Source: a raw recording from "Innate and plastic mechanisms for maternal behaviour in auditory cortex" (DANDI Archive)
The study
Mouse pups away from the nest emit ultrasonic distress calls, and virgin females can learn to retrieve them while co-housed with a mother and litter. The authors imaged calcium in excitatory or inhibitory neurons of female auditory cortex while playing tones, recorded pup calls, or calls morphed to be faster or slower.

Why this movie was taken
It is one of many recordings made at baseline, at first retrieval and 24 h later; retrieval was tested every 12 h. This C57BL/6 virgin was imaged in vivo 24 h after first retrieving. Prototypical calls (the most common interval between syllables) and non-prototypical calls were played; the session label lists j8a (prototypical), j1a and j3a (non-prototypical). Sound times are not stored. The single grey panel is two-photon imaging of a calcium indicator (type not recorded) in inhibitory neurons; cells brighten as calcium rises with firing. The excerpt covers raw frames 260-493 of 1220, 58.62 s at about 0.26 s per frame, with a 5-frame (1.3 s) running mean and slight smoothing, so brief events are blurred. Fine flickering grain is photon noise. Motion and bleaching are uncorrected, contrast is fixed, scale is unknown, and the picture may be rotated or mirrored. It was not chosen for its content and may be uneventful.

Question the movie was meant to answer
Do inhibitory neurons respond to pup calls at this stage, and do responses differ between call types?

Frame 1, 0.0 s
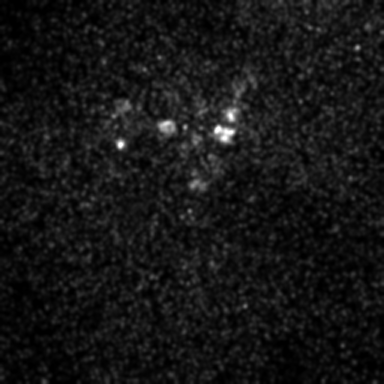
Inhibitory neurons of auditory cortex are a minority, roughly a fifth or fewer of cortical neurons, and here only a small cluster stands out from dim surroundings, as expected when the indicator is restricted to them. They release GABA onto nearby excitatory cells and onto each other, so their firing sets how strongly, and with what timing, the cortex answers a sound. Thalamic and local excitatory input drives them; spikes open voltage-gated calcium channels, and the indicator reports the calcium rise, which outlasts the spikes. In other work on mothers and experienced caregivers, inhibition becomes better matched to excitation for pup calls. This recording asks whether these cells in a new retriever respond to calls, and whether syllable rate matters.

At this moment one neuron near the middle of the cluster shows a brighter rim around a dimmer centre, the usual look of cytoplasmic indicator sparing the nucleus. Fainter, less defined bodies lie on either side, probably quieter, weakly expressing or out of focus. The brightest lobed group could be one or more calcium-loaded cells, or overfilled or autofluorescent material; the small compact spot may be a process or debris. A single frame cannot separate firing from expression level, so this is only a baseline for comparison.

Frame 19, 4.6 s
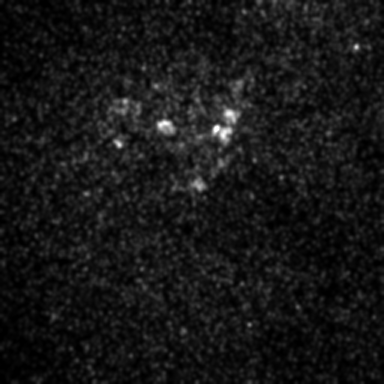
The inhibitory cluster shows no clear shared calcium rise over these 4.6 s, but one source gives a brief local candidate. A faint body between the middle neuron and the lobed group about doubles in brightness by 1.5-2.0 s and is back to its starting level by 4.6 s. A short burst of spikes, followed by calcium being pumped out and buffered, could produce this. However, the round member of the lobed group dims and shrinks at 1.8 s, just as the faint cell on the group's far side brightens, so a brief focal shift, as from breathing or brain movement, is at least as likely.

The middle neuron also ends about a quarter brighter than at 1.5-3.5 s, mostly along one side of its rim. A few extra spikes could cause this, but the dim neighbour beyond it becomes more ring-like, again suggesting a change of focus. The lobed group's brightest parts sit at the limit of the display, so they would hide a modest rise. Weak or sparse firing could be lost in the noise, and without sound times this stretch says nothing about call preference.

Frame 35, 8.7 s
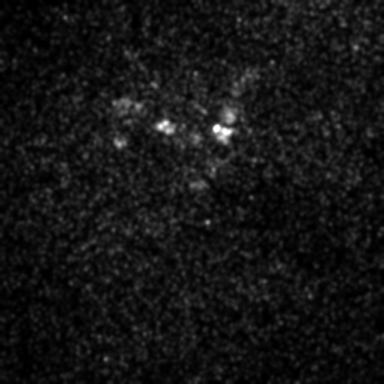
The inhibitory neurons show no lasting shared calcium rise, and the clearest changes are local rises that fade again. The lower body, a faint soma beneath the lobed group, is brightest near 5 s and has lost about half its signal by 8.7 s. The faint cell on the far side of the lobed group brightens briefly between about 5.9 and 7.2 s, then fades. In both, modest firing followed by calcium clearance would fit. However, the small compact spot is brightest near 6.5 s, falls by half by 7.9 s, then partly returns, broader, and a small structure drifting through focus could do the same.

The middle neuron keeps its earlier gain, staying about a fifth brighter than in the first few seconds while its rim changes pattern. Continued low-rate firing could hold it there, as could a lasting change in depth. The lobed group now seems to be at least two sources: its outer lobe softens and dims while the inner pair stays intense, which argues against bleaching or a uniform loss of light. The pair is too close to the display limit for its steadiness to separate autofluorescence from activity. None of this shows a call response.

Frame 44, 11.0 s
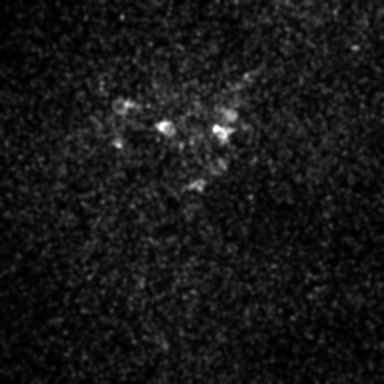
Several inhibitory neurons look brighter or better defined from about 9-10 s, a change shared across much of the cluster. The dim neighbour beyond the middle neuron regains a clear ring and then brightens on one side. The middle neuron gains about a tenth and its signal gathers on one side. Below the lobed group the lower body brightens by 10.2 s while its companion becomes ring-like by 10.8 s. Common excitatory input could do this, with a few spikes in each cell adding calcium.

However, a change in focus or a stiller brain could explain much of it: nuclei become distinct from cytoplasm, the small spot tightens, and a faint process on the far side of the lobed group narrows to a line. Calcium alone would not sharpen all of these. The lower body nearly doubles from its low at 8.7 s, but that only returns it to about its level near 7 s. The lobed group's inner pair shows no matching rise, and its outer lobe brightens around 9.5-10.2 s, then softens. A call response remains unproven.

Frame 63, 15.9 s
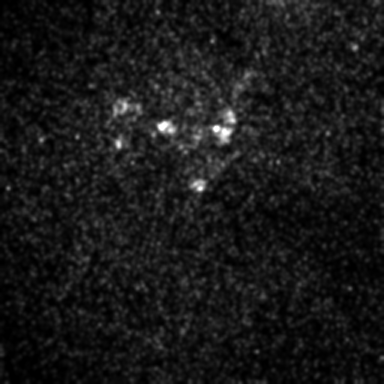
Three inhibitory neurons now climb to a shared high: the middle neuron, the dim neighbour and the lower body. By 15.9 s the middle neuron is about a tenth brighter than at 11.0 s, the neighbour about a quarter and the lower body more than half. Common excitatory drive, with repeated spiking loading calcium faster than it is cleared, would raise several cells like this. It is not lockstep: the lower body peaks near 14.1 s, loses over a third by 15.4 s and recovers, while the neighbour gains mainly after 15 s.

Focus remains a rival cause. The lower body loses its tapering extension after 11.8 s and becomes a compact soma, and the neighbour shows a dark nucleus inside a cytoplasmic ring from 13.3 to 15.1 s. Yet the brain hardly slides sideways, and somata are less sensitive to small depth shifts than tiny structures [PMC7318612], so firing should not be dismissed. A small separate spot beside the neighbour more than doubles by 14.6 s, then fades out of step with that soma, so it is probably a process. The inner pair shows no comparable climb. With no sound times, none of this can be tied to a call.

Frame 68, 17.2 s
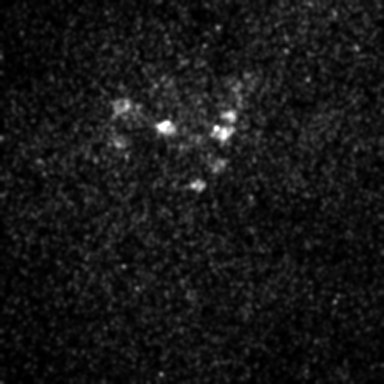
The middle neuron keeps gaining signal, rising a further seventh by 17.2 s, and the dim neighbour stays at its high. The companion between the lower body and the lobed group gathers from a faint streak into a compact soma from about 16.4 s and brightens by roughly two thirds. Shared excitatory drive could hold calcium up in these cells together, and the middle neuron brightens over its whole soma rather than along one edge.

Other members move the opposite way, which suits a small shift in depth acting as well. The lower body shrinks and loses about a fifth of its signal, and the small compact spot broadens into a dim, soma-sized crescent, so it may belong to a cell rather than being debris, as first suggested. The outer lobe separates more clearly from the inner pair, supporting at least two sources there. Because the running mean spans this whole interval, the apparently gradual changes could have been quicker. No call response is shown.

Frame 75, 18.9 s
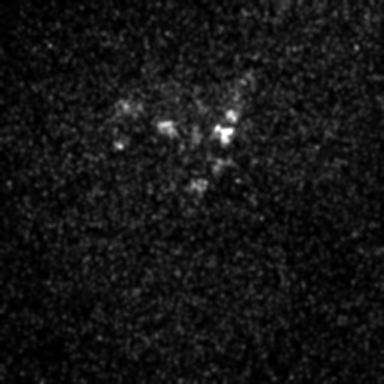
The shared high ends: the middle neuron, the dim neighbour and the lower body all dim together from about 18.2 s. The middle neuron peaks at 17.7 s and the neighbour at 17.9 s, some 60% and more above their levels in the first seconds, and by 18.9 s they have lost roughly 40% and 50%; the lower body loses about a third. Because the climb took many seconds, this was not a two-second transient. Spiking that stops, followed by calcium clearance, could bring three cells down at once.

The speed and the shapes favour movement for much of the fall. It is nearly as abrupt as the 1.3 s averaging can show, and the brain slips slightly sideways just then. The neighbour's ring turns into a streak, the lower body spreads into a dimmer ring, and its companion thins. The small spot begins to tighten, a faint body emerges between the middle neuron and the inner pair, and the pair's larger partner brightens. At the peak the middle neuron still seems to hold a small dim nucleus inside a bright rim, so its brightness was not simply a slice missing the nucleus. The elevation itself may therefore include firing, but no call response is shown.

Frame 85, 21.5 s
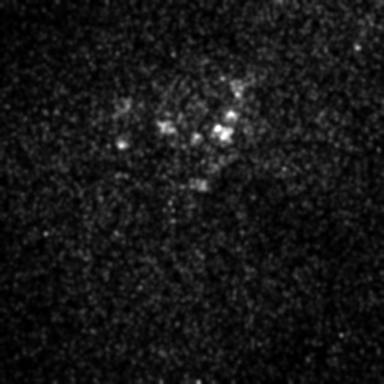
The inhibitory neurons again change out of step, so a moving imaging depth explains more here than a shared sound-driven calcium rise. The dim neighbour regains a faint ring and adjacent small spot around 20.2-20.7 s, the pairing seen at 13.3-15.1 s, then fades. The companion meanwhile thins to a faint trace, and the lower body flattens.

Two sources brighten late. The faint body between the middle neuron and the inner pair condenses from a streak into a compact spot from 20.7 s, and the faint cell beyond the outer lobe, which had faded by 8.7 s, more than doubles and is brightest at 21.5 s. Spiking could add calcium to either, but both also change shape. The middle neuron fills and regains about a quarter of its signal around 20.2-21.0 s, then dims again. That partial rebound stays well below its 17.7 s peak and the neighbour and lower body do not share it, so it is not a repeat of the joint high. No call response is shown.

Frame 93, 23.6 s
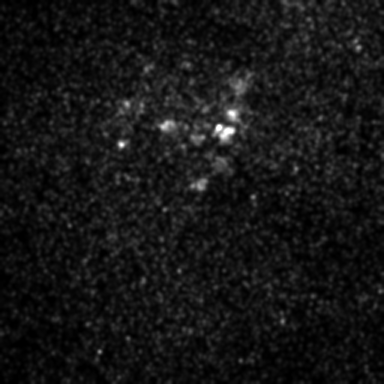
The inhibitory neurons still give no shared calcium rise, and the companion between the lower body and the lobed group again changes from a streak into a rounded, dim soma, from about 22.8 s, as the lower body narrows. The pairing resembles 17.2 s, but the middle neuron and dim neighbour are now only about half as bright and the brain has slipped further sideways, so the tissue is not simply back in its earlier position. Movement still explains the new outlines more simply than renewed firing, although the lower brightness of those two cells may also reflect less calcium.

The faint body between the middle neuron and the inner pair fades from a compact spot by 22.3 s, as calcium clearance after brief firing would predict. It then returns as a broader, dim patch, which weakens its case as an activity candidate. The cell beyond the outer lobe likewise loses its bright point and spreads. The outer lobe softens around 22.3-22.8 s and recovers by 23.6 s, while the inner pair stays bright, so any calcium change there is not shared. No call response is shown.

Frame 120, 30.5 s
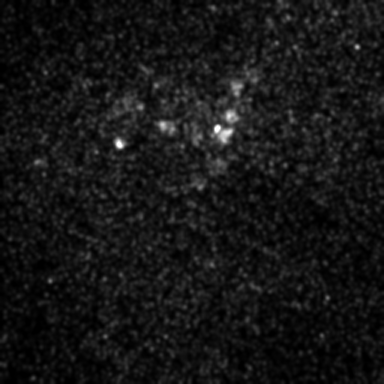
The three inhibitory somata that shared the earlier high now reach a shared low: the middle neuron, the dim neighbour and the lower body are all near their dimmest by 30.5 s. The middle neuron, having shown a rim around a dim centre at 29.2 s, weakens, and the lower body nearly vanishes over the last second. Less excitatory drive, or inhibition from other interneurons, would lower their calcium together.

The compact spot does the opposite. It dims and stretches around 25.9 s, recovers by 27.1 s, dims again by 29.2 s, then becomes about half as bright again and fuller at 30.5 s. Calcium entering a process or small part of a cell could do this, but one small source sharpening while several somata fade is also what a depth shift would produce. The cell beyond the outer lobe elongates toward it from 27.1 to 29.2 s, then looks compact again, probably as a process passes through focus. In the inner pair, the larger partner softens slightly by 30.5 s. Its small round neighbour stays intense, but it is at the display limit, so its apparent steadiness cannot separate autofluorescence from activity. No call response is shown.

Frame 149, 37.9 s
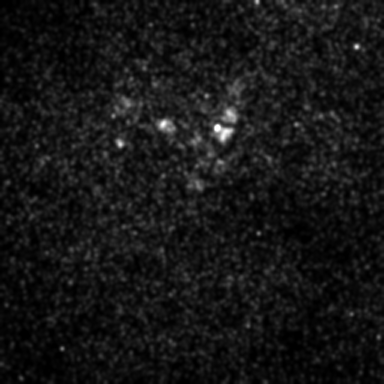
The inhibitory neurons still show no shared calcium rise, but the dim neighbour beyond the middle neuron gives one brief, local candidate. A bright point appears within its soma at 31.7 s and is gone by 33.0 s, leaving a diffuse ring. A few spikes followed by fast calcium clearance could do this. However, the compact spot dims sharply at the same moment and recovers as the point disappears, so a quick depth shift bringing one structure into focus and another out is more likely. That rapid reversal also weakens the spot's 30.5 s brightening as evidence of firing.

The faint body between the middle neuron and the inner pair breaks into small points around 33.0 s and fades by 34.3 s, perhaps processes crossing the focal plane. The lower body returns, so its loss at 30.5 s was temporary, while the cell beyond the outer lobe blurs into a faint streak. The middle neuron is brighter at 34.3 and 37.9 s but weaker in between, so it shows no sustained gain. No call response is shown.

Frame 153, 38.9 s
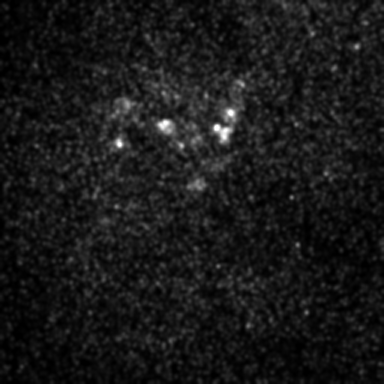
Several inhibitory neurons brighten together over this second, the nearest thing to a shared rise since the joint high that ended near 18 s. The same three somata take part: the middle neuron gains about a third, filling from a one-sided patch into a fuller soma, the dim neighbour about a third and the lower body nearly half. The compact spot also strengthens, and the outer lobe condenses into a bright point by 38.4 s and keeps it. A few spikes in each cell could add calcium this quickly, and the 1.3 s running mean would stretch even an abrupt rise into this ramp. The brain hardly slides sideways meanwhile.

Against that, the companion spreads from a small soma into a faint smear, a tiny point emerges beside the middle neuron, and another appears in the cell beyond the outer lobe. Structures swapping in and out suggest a depth shift without sideways motion. In the inner pair, the round member seems to shrink slightly as its partner fills. The three somata are the best activity candidates; a decay without reshaping would strengthen them. Without sound times, the rise cannot be tied to a call.

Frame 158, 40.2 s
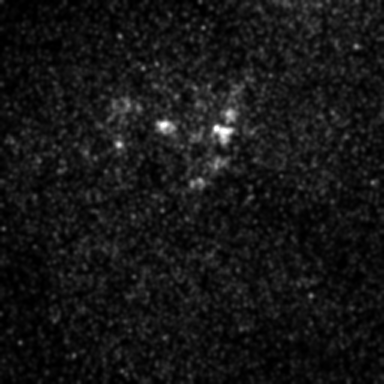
The shared brightening now recedes only partly. The middle neuron loses about a tenth of its signal by 40.2 s and returns to a one-sided rim, the dim neighbour loses about a fifth and the lower body about a tenth. Calcium being pumped out after a few spikes would give such a gentle joint decline, and the middle neuron stays well above its level before the rise. The outer lobe loses its bright point from about 39.4 s, but it broadens into a soft, soma-sized patch as it dims, which suits a point-like structure leaving focus better than decay.

Other changes also suit a depth shift. The companion gathers from a smear into a small soma by 39.7-40.2 s as the lower body shrinks slightly, the same pairing seen near 17.2 and 23.6 s. The compact spot dims and the tiny point beside the middle neuron disappears. Against this general fading, the inner pair's larger partner fills until the two nearly merge; spiking could add calcium there, but its changing outline leaves focus just as likely. No call response is shown.

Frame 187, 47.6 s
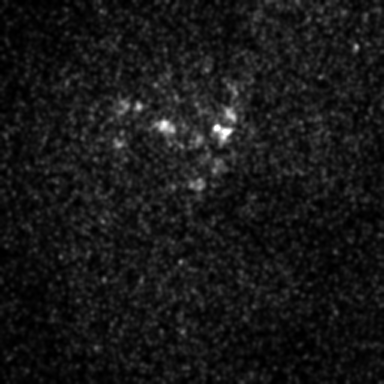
The inhibitory neurons mostly follow their own courses over these 7 s. The lower body gives the strongest somatic change, brightening by about three quarters to a peak near 43.3 s and falling back by 46.3 s. Spiking followed by calcium clearance could do this, but it fills as its companion thins to a streak around 42.7-44.0 s, then looks ring-like at 46.3 s as the companion becomes a patch, continuing their depth-linked alternation. The dim neighbour also brightens near 42.7 s, though briefly, and the middle neuron dips around 43-44 s, so no rise is shared by all three.

The outer lobe tightens and brightens at 42.7 s, softens, then elongates at 46.3 s, so it fails to decay without reshaping. The inner pair's larger partner steps up by about a fifth at 44 s and stays brighter, which sustained firing or a new slice of the cell could explain. The faint body between the middle neuron and the inner pair gathers into a small patch between 44.0 and 46.3 s, then fades by 47.6 s. A thin process beyond the outer lobe appears at 45.1 s and is lost again. The small spot beside the dim neighbour doubles by 47.6 s while that soma barely changes, so it probably reflects a separate process. No call response is shown.

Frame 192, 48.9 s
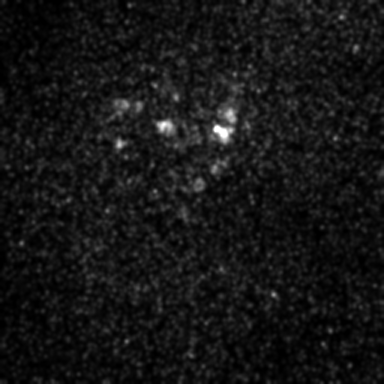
The inhibitory neurons show no shared calcium rise, but the inner pair gives a local candidate. The larger partner fills from about 48.1 s, and by 48.4 s the two members nearly merge and stay bright. A few spikes could load its cytoplasm with calcium, blurred into this ramp by the running mean. The same merging appeared near 40.2 s alongside a depth shift, however, so focus is an equally good explanation.

The other cells favour that shift. The lower body shrinks into a dim ring around a darker nucleus by 48.6–48.9 s, while the companion condenses at 48.1 s and then breaks into smaller pieces. The outer lobe rounds into a broader soma, the faint body between the middle neuron and the pair disperses, and the compact spot tightens and brightens. The spot beside the dim neighbour fades while that soma persists, supporting a separate process there. No call response is shown.

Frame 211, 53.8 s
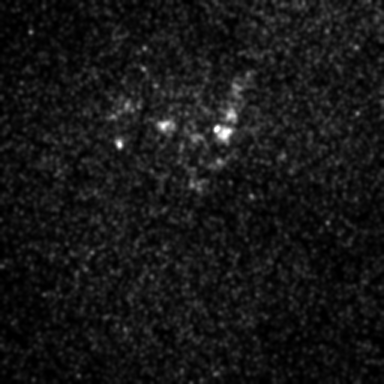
The inhibitory neurons still show no shared calcium rise; the clearest change is a faint, beaded extension emerging beyond the outer lobe. It is visible from 51.2 s and becomes stronger and patchier by 53.8 s, while the lobe itself does not brighten in step. A dendrite tilting into the focal plane explains this better than somatic firing, although local calcium entry could add to it. What I called a separate cell beyond the lobe may therefore be partly a process of this neuron.

The inner pair separates again by 49.7–50.4 s, yet the larger partner stays bright to the end. Without a decay, its 48.4 s filling looks less like a brief spike response. The lower body fills by 52.2 s, then fades and fragments, while the dim neighbour loses its outline and the compact spot brightens at 53.8 s. These opposite changes again favour a depth shift, and no call response is shown.

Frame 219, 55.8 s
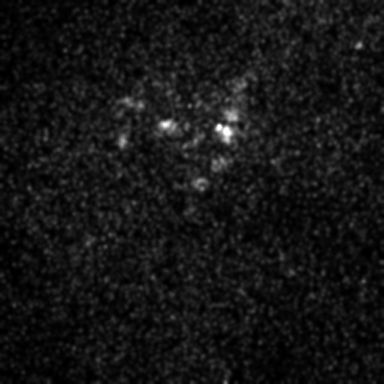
The inhibitory neurons still show no shared calcium rise, and the brain slips sideways by about a tenth of a soma's width over these 2 s, one of the largest displacements in the recording. The lower body and its companion become clearer together as it does so. The lower body is flattened and faint until about 54.8 s, then gathers into a small ring around a darker nucleus from 55.0 s, and the companion becomes a rounded soma by 55.5 s. Common excitatory input could load both with calcium, yet the emerging nucleus and the simultaneous slip point to somata entering the focal plane. Their alternation is therefore less strict than I described.

Other cells change in ways that suit movement. The compact spot dims from 54.5 s and then stretches into a soft patch, while the dim neighbour shows a ring at 54.5-55.0 s, then breaks up and loses about half its signal by 55.5 s. The beaded extension fades as the outer lobe persists and broadens, supporting a dendrite leaving focus rather than somatic firing. The middle neuron and inner pair stay bright without a clear rise and decay, so no call response is shown.

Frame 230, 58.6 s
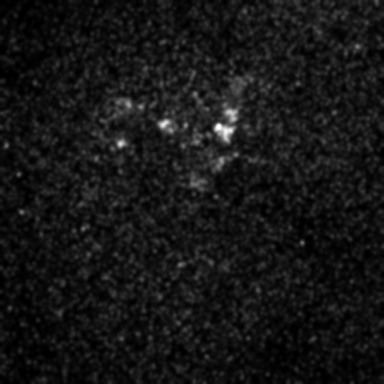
The inhibitory neurons end the excerpt without a shared calcium rise. The lower body loses the ring around its nucleus between 56.3 and 57.3 s and becomes a diffuse patch. Its companion flattens by 56.8 s, then lengthens, and by 58.6 s a faint thin line runs on from it. This is probably a dendrite tilting into the focal plane, which would make the companion's recurring streaks slices along soma and dendrite rather than changes in firing.

In the inner pair, the larger partner loses about a sixth of its signal around 56.8-57.3 s, then partly refills by 58.1 s; the round member, at the display limit, cannot be judged. Calcium clearance followed by renewed spiking could do this, but the outer lobe sharpens and the compact spot tightens by 58.6 s as the brain slips part of the way back, so movement remains simpler. Across these 58.6 s the strongest sign of shared activity was the joint high of the middle neuron, dim neighbour and lower body that ended near 18 s. Without sound times or motion correction it cannot be called a response, and weak responses and call preference remain untested.

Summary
Inhibitory neurons in auditory cortex receive thalamic and local excitatory input and release GABA onto excitatory cells and each other, shaping the strength and timing of sound responses. Their spikes admit calcium, which brightens the indicator and is cleared more slowly than it enters.

Over 58.6 s, the main event was a shared, slow change in three of the somata. The middle neuron, the dim neighbour and the lower body climbed unevenly from about 9-11 s and by 15.5-18 s were some 60-80% brighter than in the first 4 s. They dimmed together between about 18.2 and 19.2 s, reached a shared low near 30.5 s, and rose together again by about a third to a half at 37.9-38.9 s. The outer lobe and inner pair did not follow the first climb. Shared excitatory drive could explain it, and somata are less sensitive to small depth shifts than tiny structures [PMC7318612]. But the abrupt fall came with reshaping and a small sideways slip of the brain, so movement probably contributed. Most other changes were local and looked like structures entering or leaving focus.

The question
The movie does not answer whether these inhibitory neurons respond to pup calls, or whether prototypical and non-prototypical calls differ. No rise can be tied to a sound, because sound times are missing. The joint high ending near 18 s and the joint rise at 37.9-38.9 s are the best candidates for activity, but neither is separated from movement. This is not evidence that the cells ignore calls: motion, noise and the 1.3 s average could hide small responses, the brightest sources sit at the display limit, and inhibition of dim cells would be hard to see. An answer needs stimulus times, motion correction and repeated trials.

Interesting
1. The middle neuron, dim neighbour and lower body vary together over tens of seconds (correlations about 0.65-0.75). In another recording of what appears to be the same field they did not (about -0.3 to 0). A changing shared drive is possible, and so is slow depth drift (low confidence in either). A calcium-independent fluorophore imaged alongside, or rapid volumetric imaging, would separate them.

2. The inner pair's round member reaches the display limit in every frame, so its steadiness is partly clipping. It did dim briefly near 1.8 s. It could hold autofluorescent material, be overfilled with indicator, or have persistently high calcium; its cause is uncertain. Unclipped data would show its real variation, emission spectra would test for autofluorescence, and targeted recording would test for firing.

3. The companion may include a dendrite. A faint diagonal streak at 15.9 s follows a similar path to the extension at 58.6 s, where a thin line continues beyond it. I am moderately confident it is a process, but not which cell owns it. A depth stack could trace it; motion-corrected imaging during calls could then ask whether its calcium changes separately from the soma.

